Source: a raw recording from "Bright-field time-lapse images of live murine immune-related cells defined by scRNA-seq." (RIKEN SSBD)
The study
The depositors filmed single live mouse cells in bright field, then isolated each with an automated cell picker and profiled it by single-cell RNA sequencing, which gave its type. One set covers three cell lines (T cell, leukemia, hematopoietic progenitor), apparently imaged as a mixture (inferred from the file name); the other covers primary blood CD4+ T, CD8+ T and B cells.

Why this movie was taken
It is one of many recordings in a collection pairing live-cell images with a sequencing-defined type; it was not chosen for any event. This cell was assigned to the T cell line. No treatment, stimulus or control is recorded; medium, temperature and substrate are unknown. Nikon Ti2-E, 20x objective, transmitted light, one focal plane, no fluorescent marker: grey levels are optical contrast and depend on focus. 30 frames, 1 min apart, 0 to 29 min. The 32 x 32 µm crop appears re-centred on the cell in each frame (inferred), so travel across the dish cannot be read. Frames were enlarged 4x from 100 x 100 px (0.08 µm per pixel as shown), with one fixed contrast; none were dropped or averaged.

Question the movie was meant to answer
No specific question is recorded for this file; neutrally, what do the outline, size and internal bright-field texture of this cell look like, and do they change over 29 min?

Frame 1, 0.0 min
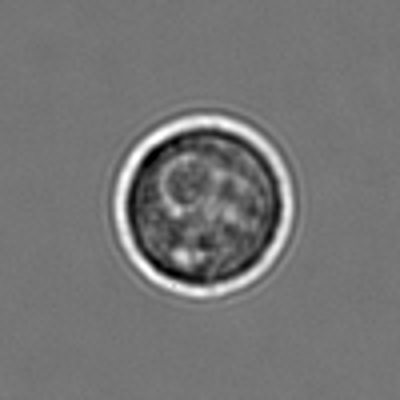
This is one living mouse T cell-line lymphocyte, an identity assigned later by single-cell RNA sequencing rather than by anything visible here. Such lines proliferate continuously, and in lymphoid blasts generally a large nucleus with prominent nucleoli leaves a modest shell of cytoplasm holding mitochondria, vesicles and sometimes lipid droplets. Beneath the plasma membrane, an actomyosin cortex holds tension. Without adhesion or a polarising cue, that tension, balanced by internal pressure, rounds the cell up; on a permissive surface or with chemokine, T cells can instead extend a leading edge and a uropod. With no stimulus recorded, the film probes resting behaviour: whether shape, size or internal organisation changes over 29 min.

At the start the cell is rounded and unpolarised, about 12–14 µm across, with no protrusion, bleb or cleavage furrow. Its smooth, continuous, strongly refracting edge suggests an intact membrane, though brightfield alone cannot prove viability. Inside, a rimmed round body about 4 µm wide sits off-centre; it could be a large nucleolus, a nuclear lobe or a vacuole. Small bright spots near it and near the cell margin are probably vesicles or lipid droplets, although focus can also make them bright. The nuclear boundary is not clear, so cell-cycle stage cannot be assigned.

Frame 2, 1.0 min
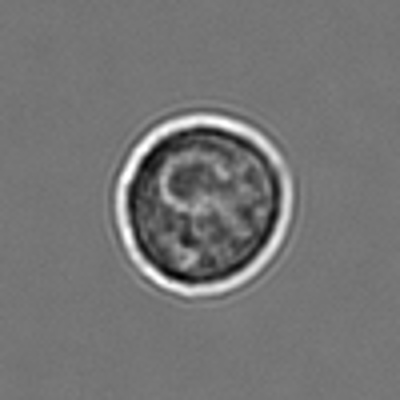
The cell keeps its overall size and rounded, unpolarised form while its interior rearranges within a minute. The small bright bodies near the margin lose their compact, paired look and the mottling between organelles takes a new pattern. Vesicles and mitochondria in living lymphocytes are commonly displaced this fast, by motors on microtubules and by ATP-dependent jostling of the cytoplasm, so that is a probable cause. A slight roll of the cell or a focus shift could produce the same change, because only one plane is seen.

The rimmed body stays off-centre in the same region, so it is a lasting structure, but its rim now looks wider and open toward the cell interior. That makes a simple, sealed spherical vacuole somewhat less likely, and a nuclear fold or lobe remains possible. The outline is faintly less circular, perhaps from uneven cortical tension, but one frame cannot separate this from ordinary fluctuation, and no protrusion or bleb has formed.

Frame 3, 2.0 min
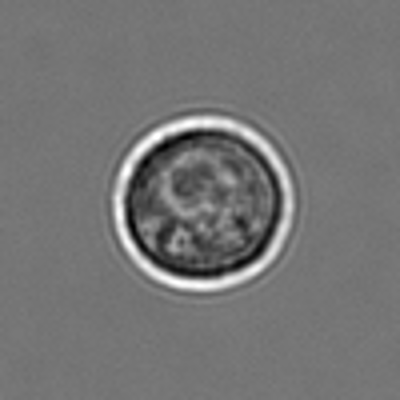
The cell stays rounded and unpolarised, and its contents begin to turn together. Since the start, the rimmed body has moved about 10° around the cell centre, and the marginal bright bodies have swung the same way. Parts on different sides moving in one sense suggest that the unattached-looking cell, or the interior as a block, rotates slightly in the plane of view. The irregular outline at 1 min has smoothed to an even, faintly oval edge. This favours a passing fluctuation over the start of a protrusion, and fits a cortex whose tension still dominates shape.

The rimmed body stays off-centre, with the bright spot on its inner flank, though its rim is softer and its dark interior more uneven. Persistence alongside softening suggests a stable structure seen at a slightly different depth or tilt, rather than one dissolving. A small ring-like body, probably a vesicle or droplet, appears about 1 µm farther from the margin, if it is the same one; in-plane turning cannot produce that inward shift. Coarse granularity is now clearer on the side opposite the rimmed body, perhaps because organelles cluster in cytoplasm beside an eccentric nucleus.

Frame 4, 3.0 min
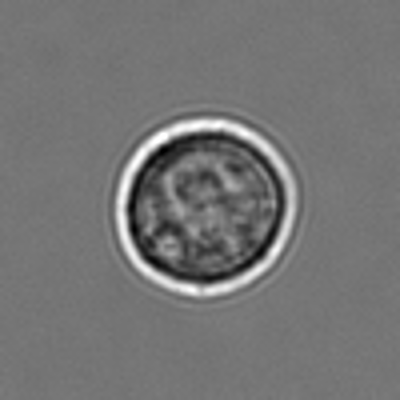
The cell's contents keep turning as a block beneath a cortex that holds it round at nearly constant size. The rimmed body and the marginal ring-like body both advance around the cell centre in the same direction, for a body turn of about 15° since the start. The rimmed body lies only about 2 µm from the centre, so a turn of about 6° in a minute shifts it barely 0.2 µm and is easy to miss. Rotation of the whole unattached-looking cell, or of its nucleus and cytoplasm together, is therefore likely; the smooth outline cannot tell which.

The ring-like body, if it is the same one, moves about 1 µm and closer to the margin, now appearing as a compact bright body with a dark slit. Rotation accounts for roughly half of that. The rest needs vesicle movement, cytoplasmic jostling or a tilt.

The rimmed body keeps one curved side, but its border toward the cell interior has faded and its dark interior has broken into patches. This weakens the sealed-vacuole reading; folded nuclear envelope or nuclear texture remains possible, but unproven. The outline is slightly angular, without a local bulge.

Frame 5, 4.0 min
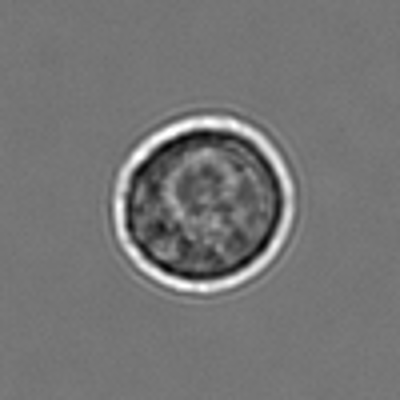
The cell remains rounded and unpolarised at nearly the same size, with its contents still shifting beneath an intact-looking cortex. One side of the outline has flattened, meeting the neighbouring margin at a blunt corner. A local difference in cortical tension, or brief pressure from contents beneath, could cause this. No bleb or leading edge extends from it, and earlier irregularities came and went, so it is not yet a polarisation event.

The rimmed body stays in place and its rim is clearer again, arching around a mottled, darker interior. This corrects the 3 min reading: the faded border was reversible, so it is weak evidence against an enclosed structure. The mottling still fits a nuclear lobe or fold, but a change in focus or tilt could alter the rim's visibility.

Near the margin, the compact slit-bearing body has become a diffuse bright patch. The vesicle or droplet has probably moved out of the plane or been displaced; its loss of contrast does not show fusion or breakdown.

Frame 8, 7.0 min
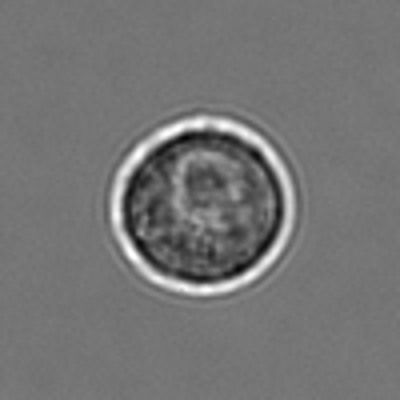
The cell's contents keep turning: from 4 to 7 min the rimmed body advances roughly 10–20° further around the cell centre, and the vesicle or droplet near the margin moves the same way. Their shared direction fits rotation of the whole loosely held cell, or of its interior, better than separate transport of each organelle. The vesicle travels farther than the body, so some local movement probably adds to the turn.

The vesicle probably survived its earlier loss of contrast, because a crisp ring with a bright centre appears at 6 min. By 7 min only short bright marks lie there, against the margin. Movement through the focal plane explains this better than repeated formation and breakdown; exocytosis cannot be inferred.

The flattened side and blunt corner soften at 5 min and give way to a smoother, faintly oval outline by 6–7 min, with no bleb or leading edge. Tension redistributing through an actomyosin cortex could do this, though a small tilt could also carry the flat region out of profile. The rimmed body now has a sharper, straighter outer flank and a narrower dark interior. A nuclear lobe or fold seen at a changing tilt remains plausible, unproven.

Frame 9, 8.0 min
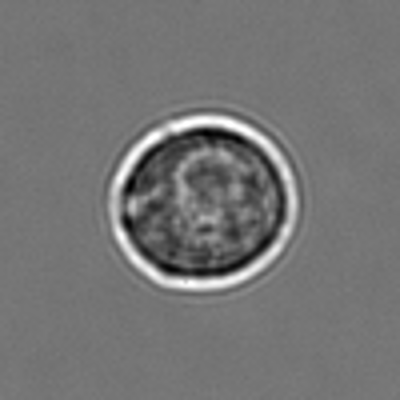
The cortex loses its even balance: within a minute the cell becomes faintly oval, about 0.4 µm longer on one axis and 0.2–0.3 µm shorter on the other. One flank flattens into a blunt corner, with a shallow kink in the opposite margin. Similar flattening at 4–5 min had relaxed by 6 min, so this looks like another fluctuation in actomyosin tension rather than progressive polarisation. No bleb or leading edge extends outward.

The contents turn again. The rimmed body advances another 6–9° around the cell centre, reaching about 45° from its starting bearing, too steady an advance to call it fixed in place. A bright body now lies against the inner edge of the cell, interrupting its dark border, with a faint streak running inward. It may be the one seen about 2 µm along the margin at 7 min; rotation would explain up to half of that distance. It is probably a vesicle or droplet just beneath the cortex. A small membrane fold would look similar, and neither fusion nor secretion can be inferred.

The rimmed body's outer flank is curved again and its interior is less dark. The straightening at 7 min was therefore reversible, consistent with changing tilt or a deformable nuclear lobe.

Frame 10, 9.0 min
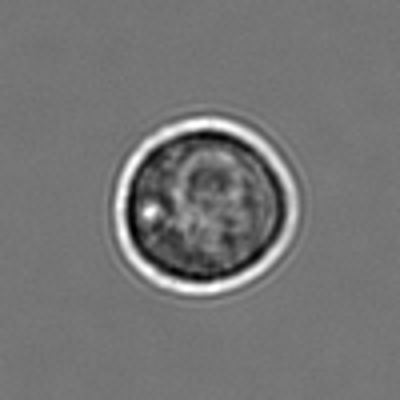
The cell probably carries a vesicle or lipid droplet inward from its cortex. The bright body that interrupted the cell's dark border at 8 min is now a compact, very bright spot nearly 1 µm deeper, and the border beside it is continuous again. If it is the same body, this weakens the membrane-fold alternative and gives no support to secretion there. Motor transport or cytoplasmic jostling could move it this far in a minute; its greater brightness may only mean better focus.

The cortex has also relaxed the flattened flank, corner and kink seen at 8 min. A new blunt apex appears across the cell from the bright body, between two straighter flanks. Because irregularities arise at different sites, shifting cortical tension or cell roll remains likelier than a fixed front, though an early bulge cannot be excluded.

The rimmed body holds its position with a softer rim and a more compact dark interior, still unidentified.

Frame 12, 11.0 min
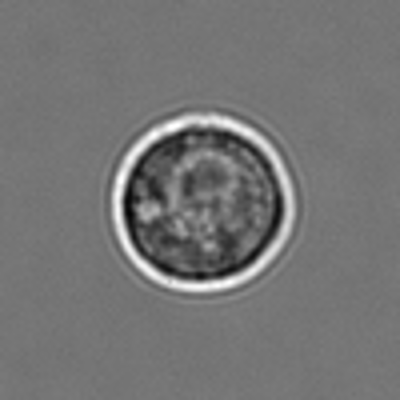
The cell's inward-moving vesicle or droplet stalls. The bright body stays within a few tenths of a micrometre of its 9 min position through 10 min, then fades by 11 min to a broader, dimmer patch in the same place. This weakens the idea of sustained motor transport toward the centre; a brief displacement followed by confinement in crowded cytoplasm fits better. Drift out of focus probably explains the fading, without implying fusion or breakdown.

The cortex smooths the blunt apex by 10 min, so that apex was not an early leading edge. At 11 min a nearby flank is slightly flattened and the margin beyond the rimmed body has a faint kink with small bright spots beneath, again without a bleb.

The rimmed body's long sides open toward the cell interior at 10 min, then its rim arches over a smoother interior at 11 min. Its stable width and position suit a nuclear lobe or fold seen at changing depth, though its identity remains unproven.

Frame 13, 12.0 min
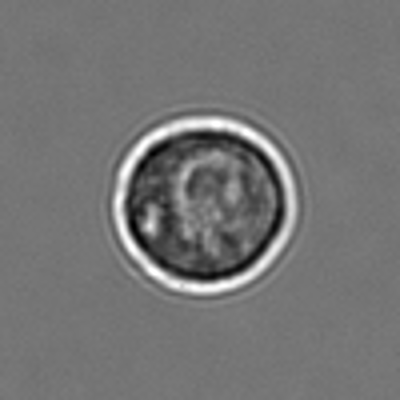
The cell's peripheral vesicle or droplet regains contrast after fading at 11 min, so that fading was not loss of the organelle. The broad patch is now a streak about 2 µm long, lying roughly along the cortex, with its brightest end almost 1 µm farther along the margin. Two neighbouring vesicles separating in the plane, or one tilted or stretched organelle, could look like this. The shift along the cortex slightly weakens the tight-confinement reading from 11 min, but still gives no inward transport; cell roll could also contribute.

The cortex loses the faint kink beyond the rimmed body, where the border is again continuous and the small bright spots have gone from view. Flattening on flanks across the cell leaves it slightly oval, without a bleb or leading edge, as in earlier fluctuations.

The rimmed body keeps its place and width, but its far side now shows as a separate bright bar and its rim opens inward. This matches its form at 10 min, so its changes recur rather than progress.

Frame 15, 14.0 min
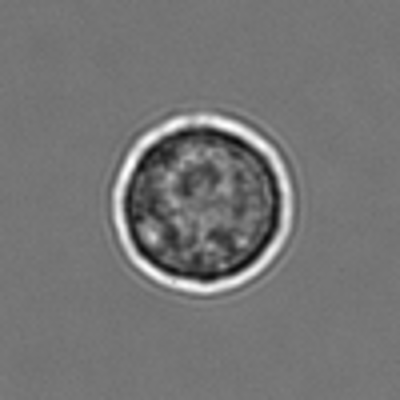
The cell's contents partly turn back, by roughly 10° between 12 and 14 min, with the rimmed body and the peripheral vesicle or droplet moving in the same sense. The vesicle contracts from a streak to a compact spot at 13 min, then lies about 1.3 µm farther along the margin. Much of that shift is probably carried by the turn, so it is weak evidence for transport of its own, and there is no inward run.

The off-centre body looks most fully enclosed so far. At 13 min the rim closes into a nearly complete ring about 5 µm across, around an interior crossed by faint bands. By 14 min it has broken into bright granules around a smaller dark core. The closed ring revives the possibility of an enclosed body that the openings at 1 and 3 min had weakened. The banded interior argues against a clear, fluid-filled vacuole; a nuclear lobe or large nucleolus at changing depth still fits, unproven. Small bright bodies appear across the cell, probably vesicles or droplets entering focus.

The cortex loses its slight ovalness, but several shallow corners form by 14 min. Their spread around the cell fits uneven tension rather than one developing front.

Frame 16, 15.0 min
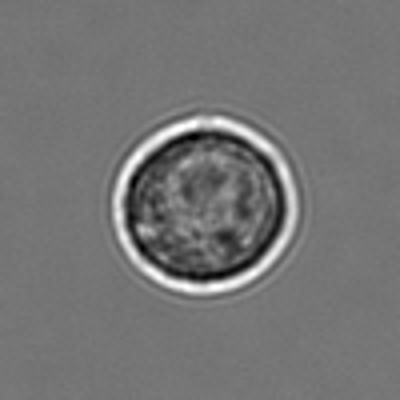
The cell's cortex lets it become slightly oval, about 0.4 µm longer on one axis and at most 0.2 µm shorter on the other, while several of the shallow corners at 14 min smooth out. One blunt corner persists beside a flattened flank near the rimmed body. Without a bleb or leading edge, this still fits uneven actomyosin tension, though tilt of a slightly non-spherical cell could also lengthen its profile.

The peripheral vesicle or droplet runs almost 1 µm back along the margin, reversing its previous direction and coming only about 0.3 µm nearer the cortex. It becomes a broader, dimmer wedge beside the cell's dark border. Such a reversal weakens steady transport and favours jostling or a small swing of the cell's contents; closeness alone does not show secretion.

The rimmed body's granules give way to a smoother arch around a wider, paler core that opens inward again. Bright bodies across the cell also dim or disappear from view, so a small focus change or roll probably explains much of this. The body's granular form was therefore not lasting fragmentation.

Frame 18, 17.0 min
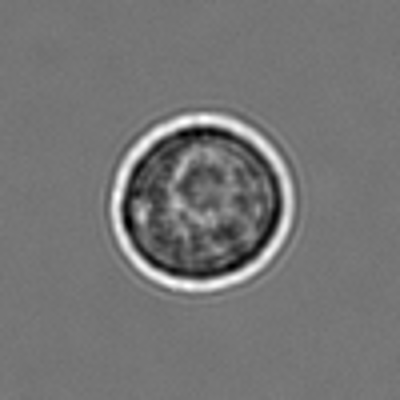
The cell's cortex regains an even balance: the blunt corner and flattened flank of 15 min have relaxed by 16 min, and at 17 min only slight ovalness remains, at nearly the same size and without a bleb or leading edge. This again fits transient tension differences rather than polarisation.

The peripheral vesicle or droplet dims against the border at 16 min, then brightens into a streak just beneath it, having shifted about 1 µm along the margin over two minutes. Its movement still follows the cortex, with no sign of inward delivery or secretion; cell roll could contribute.

The rimmed body opens inward at 16 min, while rounded dark patches separated by brighter bars stand out beside it. By 17 min these blur, and its rim extends along one flank and around the inner end, enclosing a mottled interior about 5 µm wide. This near-closure resembles 13 min, so the enclosed form recurs, probably through changing depth or tilt. A nuclear lobe or fold remains plausible but unproven.

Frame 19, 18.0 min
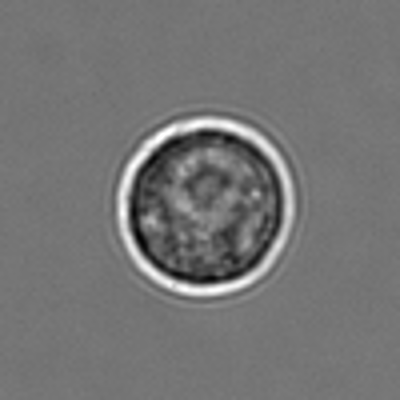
The cell's cortex pulls it back to a nearly circular profile: the long axis shortens by about 0.4 µm while the other barely changes, so the slight ovalness at 17 min was transient. One flank near the rimmed body is still somewhat flattened, with a faint kink, but there is no bleb or leading edge.

The rimmed body loses its smooth flanking rim. In its place, bright granules arch around a smaller dark ring, about 3–4 µm across, with a paler centre. This resembles its form at 14 min, so it seems to alternate between recurring views rather than break down; a nucleolus within a nuclear lobe could look like this, though that is a guess.

The peripheral vesicle or droplet blurs into a patch within about half a micrometre of its last position, still beside the cortex. Across the cell, a compact bright spot and a longer bright body become clear, probably organelles moving into focus as the cytoplasm shifts or the cell rolls slightly.

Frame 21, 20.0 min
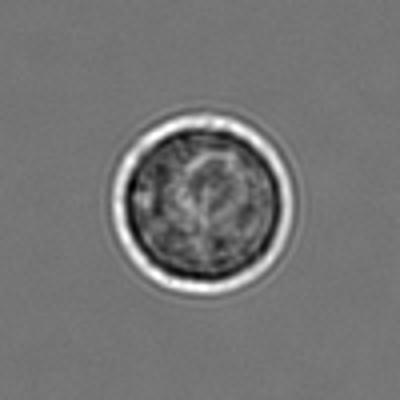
The cell's contents swing abruptly: between 19 and 20 min they turn by about 15° around the cell centre, the largest one-minute turn so far. The rimmed body moves with the general texture, and a bright patch beside the border at 20 min lies 1.5 µm along it from where the peripheral vesicle or droplet was at 18 min, in the same sense. If it is the same body, most of its shift is probably carried by this turn. A loosely held, unattached-looking cell could swing this way, as could its interior within the cortex.

The rimmed body loses its granular arch by 19 min. A smooth rim over a dark crescent replaces it, then narrows to a thin, sharp cap by 20 min, so the granules again belonged to a passing view. A pale line roughly 5 µm long now runs from its core toward the far margin. A nuclear fold seen edge-on could look like this, as could aligned organelles. Bright bodies across the cell have disappeared, consistent with slight roll or focus change.

The cortex keeps the cell round, 12–14 µm across. A shallow kink on one flank at 19 min is less distinct by 20 min, again without a bleb, leading edge or cleavage furrow.

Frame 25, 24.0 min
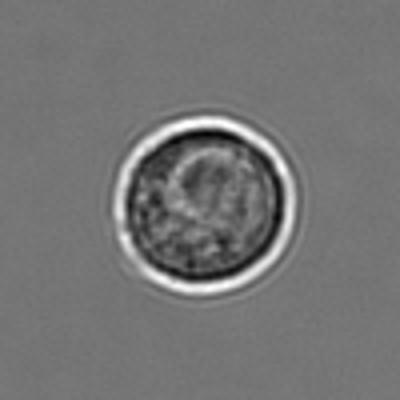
The cell's contents swing back by about 13–16° between 23 and 24 min, after holding near their 20 min orientation, so the turn at 20 min was a reversible swing. By 24 min the interior shows two zones: a smooth arch enclosing a dark mottled interior about 5 µm wide, and coarse granules crowding the cytoplasm beside it and across the cell. An eccentric nucleus displacing organelles to one side would look like this, so the nuclear-lobe reading gains some support.

The pale line of 20 min has gone by 21 min, so it is no evidence for a lasting fold. The rimmed body passes through a granular ring and a diffuse patch, then a dark curved band at 23 min, again suggesting changing depth or tilt. The peripheral vesicle or droplet sharpens at 21 min, meets the border at 22 min, then fades, showing no net inward transport. A bright body near the far margin is conspicuous only at 23 min.

The cortex keeps the cell rounded and unpolarised, 12–14 µm across. Shifting corners appear, then a flattened flank with a faint kink at 24 min, without a bleb or leading edge.

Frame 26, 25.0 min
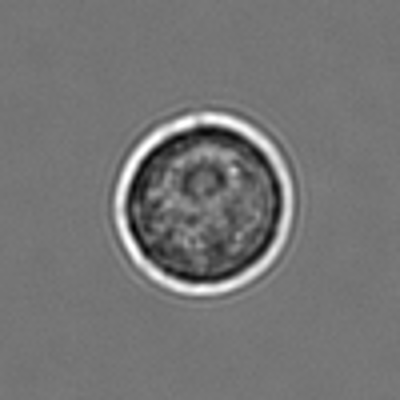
The cell's off-centre body switches back to its ringed form within a minute. The smooth arch of 24 min gives way to a dark ring about 3.5 µm across with a paler centre, surrounded by a diffuse granular halo. The cell showed nearly the same view at 14 and 18 min, so its core is probably a lasting structure seen again at a similar depth or tilt. A nucleolus within a nuclear lobe would fit, but remains a guess.

The two-zone layout of 24 min has also blurred, with granules now spread more evenly. Because that layout depended on the view, it supports an eccentric nucleus less than I suggested. A compact bright spot sharpens beside the ring, probably a vesicle or droplet entering focus.

The cortex eases the flattened flank and kink, leaving the cell nearly circular and still 12–14 µm across. A small notch now interrupts the bright edge nearest the ringed body, but no bleb or leading edge extends there.

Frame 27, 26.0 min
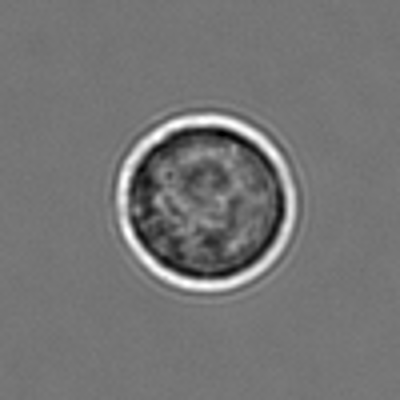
The cell's cortex keeps it round, 12–14 µm across, while tension, or the cell's tilt, shifts slightly. The profile shortens by roughly 0.4 µm along the axis through the ringed body, with little change across it. One flank beside that body flattens and gains a shallow kink. The small notch of 25 min has gone, so it was not an early bleb or membrane fold taking hold.

The off-centre body keeps its place, but its dark ring softens into an uneven, patchy band. This blurring fits a lasting core leaving its clearest view, not one dissolving; the nucleolus reading remains a guess.

Beside it, a small halo with a dark centre comes into view, probably a vesicle or droplet at a particular focal depth. The compact bright spot on the body's other flank has faded, while a fainter mark lies about 1.5 µm nearer the margin. If it is the same organelle, jostling or transport moved it outward, but roll or focus change could explain this equally well.

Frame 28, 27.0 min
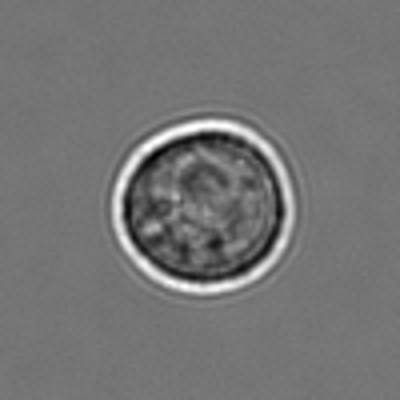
The cell's cortex gives way slightly along one axis: the profile lengthens by about 0.4 µm across the axis through the off-centre body, with less than 0.1 µm change along it. Two flanks beside that body flatten and meet at a blunt apex, making the cell faintly egg-shaped. Uneven actomyosin tension or tilt could cause this. The apex has no bleb or leading edge, and similar corners relaxed earlier, so polarisation is not shown.

The off-centre body's patchy band becomes a smoother dark arch open toward the cell interior, again a recurring view. A straight bright bar about 3 µm long now flanks it, perhaps a nuclear fold or elongated organelle.

The small halo has gone; a compact bright spot nearby may be the same vesicle or droplet at another focal depth. A bright patch also appears 1–2 µm inside the margin, near where a spot touched the border at 26 min. Inward displacement is possible, but a roll or focus change could also bring a different organelle into view.

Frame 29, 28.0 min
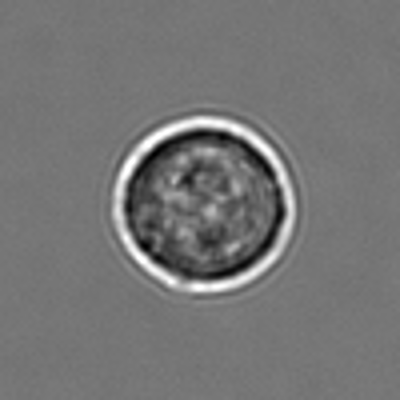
The cell's off-centre body returns to its granular, ringed form, with bright granules around an uneven dark band and paler centre. This view, also seen at 14, 18 and 25 min, comes back at irregular intervals, which favours a lasting structure sampled at changing depth or tilt over a stepwise change. A nucleolus within a nuclear lobe remains a guess. The straight bar of 27 min has gone, so it gives little support to a stable fold.

The bright patch near the margin has also gone, leaving a dark spot against the border with a faint curved mark beside it; fusion or secretion cannot be inferred. Across the cell, an elongated body sharpens almost in place, probably an organelle coming into better focus.

The cortex rounds one shoulder of the egg-shaped profile at nearly constant size, while the flank across the cell from the ringed body straightens and ends in a small kink. No bleb or leading edge extends there, so uneven tension or slight roll still suffices.

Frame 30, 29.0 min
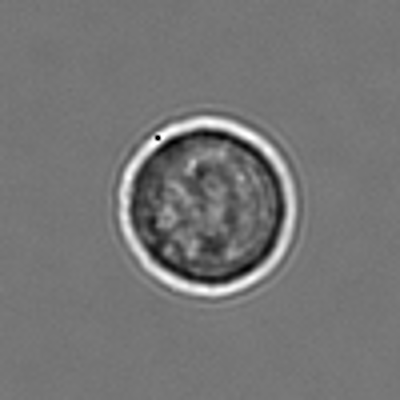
The cell's cortex restores an almost circular profile: the longer axis shortens by about 0.4 µm while the axis across it lengthens by 0.3–0.4 µm, and the straight flank and kink of 28 min soften. The apex at 27 min was therefore another reversible fluctuation in tension or tilt. A sharp black dot on the bright edge is one camera pixel wide, so it is probably an image fault, not a particle or membrane pore.

The off-centre body loses its granular ring within a minute, leaving a broken dark band around a small pale ring. Across the cytoplasm, another small ring with a dark centre appears about 2 µm inside the margin, probably a vesicle or droplet at a new depth, while the elongated body blurs.

Over 29 min the cell stays round, 12–14 µm across, without sustained polarisation, blebbing or division. Its contents have turned as a block, about 45° by 8 min and then back and forth, leaving the off-centre body some 40° from its starting bearing. Whether the whole cell or only its interior turned is unresolved, as are the remaining local movements and that body's identity.

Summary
A cortex under tension probably keeps this unattached-looking T cell-line cell round while its contents turn beneath. Elsewhere, myosin motors generate that tension and its gradients deform cells (PMC8586027); no marker shows it here. The cell is about 12.5 µm across at its dark–bright border, 14 µm with the bright halo, varying by a few percent. Flattened flanks and blunt corners form at 4, 8, 15, 24 and 27 min and mostly relax within one to three minutes. None becomes a leading edge, bleb or cleavage furrow.

Inside, an off-centre body 4–5 µm wide lasts throughout, alternating between smooth arches (7, 24 min) and granular rings (14, 18, 25, 28 min). It does not stay in place. It and a vesicle or droplet near the margin move around the cell centre in the same direction, the body by about 45° from 0 to 8 min. They swing partly back by 14 min, turn forward about 15° between 19 and 20 min, and back again at 24 min. Much of the vesicle's apparent travel is therefore carried by rotation. An inward step of about 1 µm at 9 min is not explained by in-plane turning.

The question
The movie answers partly. Outline and size are clear: round and smooth-edged, with only brief shallow departures such as 8 and 27 min, and no lasting change. Texture is clear as appearance: mottled cytoplasm, small bright bodies and one persistent rimmed body. In-plane rotation explains part of its rearrangement. Out-of-plane roll, focus change and organelle movement remain unseparated for the rest. No marker identifies the rimmed body. Three other cells of this line filmed the same way have more irregular outlines, with lobes or bulges (average elongation 8–10%, against 3% here), so this quiet round form is not general for the line.

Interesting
1. The contents rotate as a block and reverse (0–8, 12–14, 20, 24 min). The whole cell may turn because it is barely attached. By a simple estimate, heat alone would turn a free 13 µm sphere in water some 15–20° a minute, against about 6° typically here; medium currents or rotation of nucleus and cytoplasm inside the cortex could also do it. Rotation is fairly sure, its cause is not. A dot of surface label imaged with a nuclear dye would separate cell from interior rotation, and ATP depletion would test for an active drive.

2. The off-centre body repeatedly returns to similar arched and ringed views (14, 18, 25, 28 min). It could be a nuclear lobe containing a nucleolus, tilting or changing depth. I am fairly sure it persists, but unsure what it is. Live DNA dye with labelled lamin and nucleolar protein, in z-stacks, would test this; a vacuole would exclude the DNA dye.

3. The outline flattens at different sites and recovers within minutes (4–6, 8–9, 27–29 min), while sister cells form larger lobes. This could be cortical tension fluctuating below the threshold for polarisation, though tilt could mimic it; confidence is low to moderate. Three-dimensional imaging of labelled actin and myosin, with and without a myosin inhibitor, would separate these.

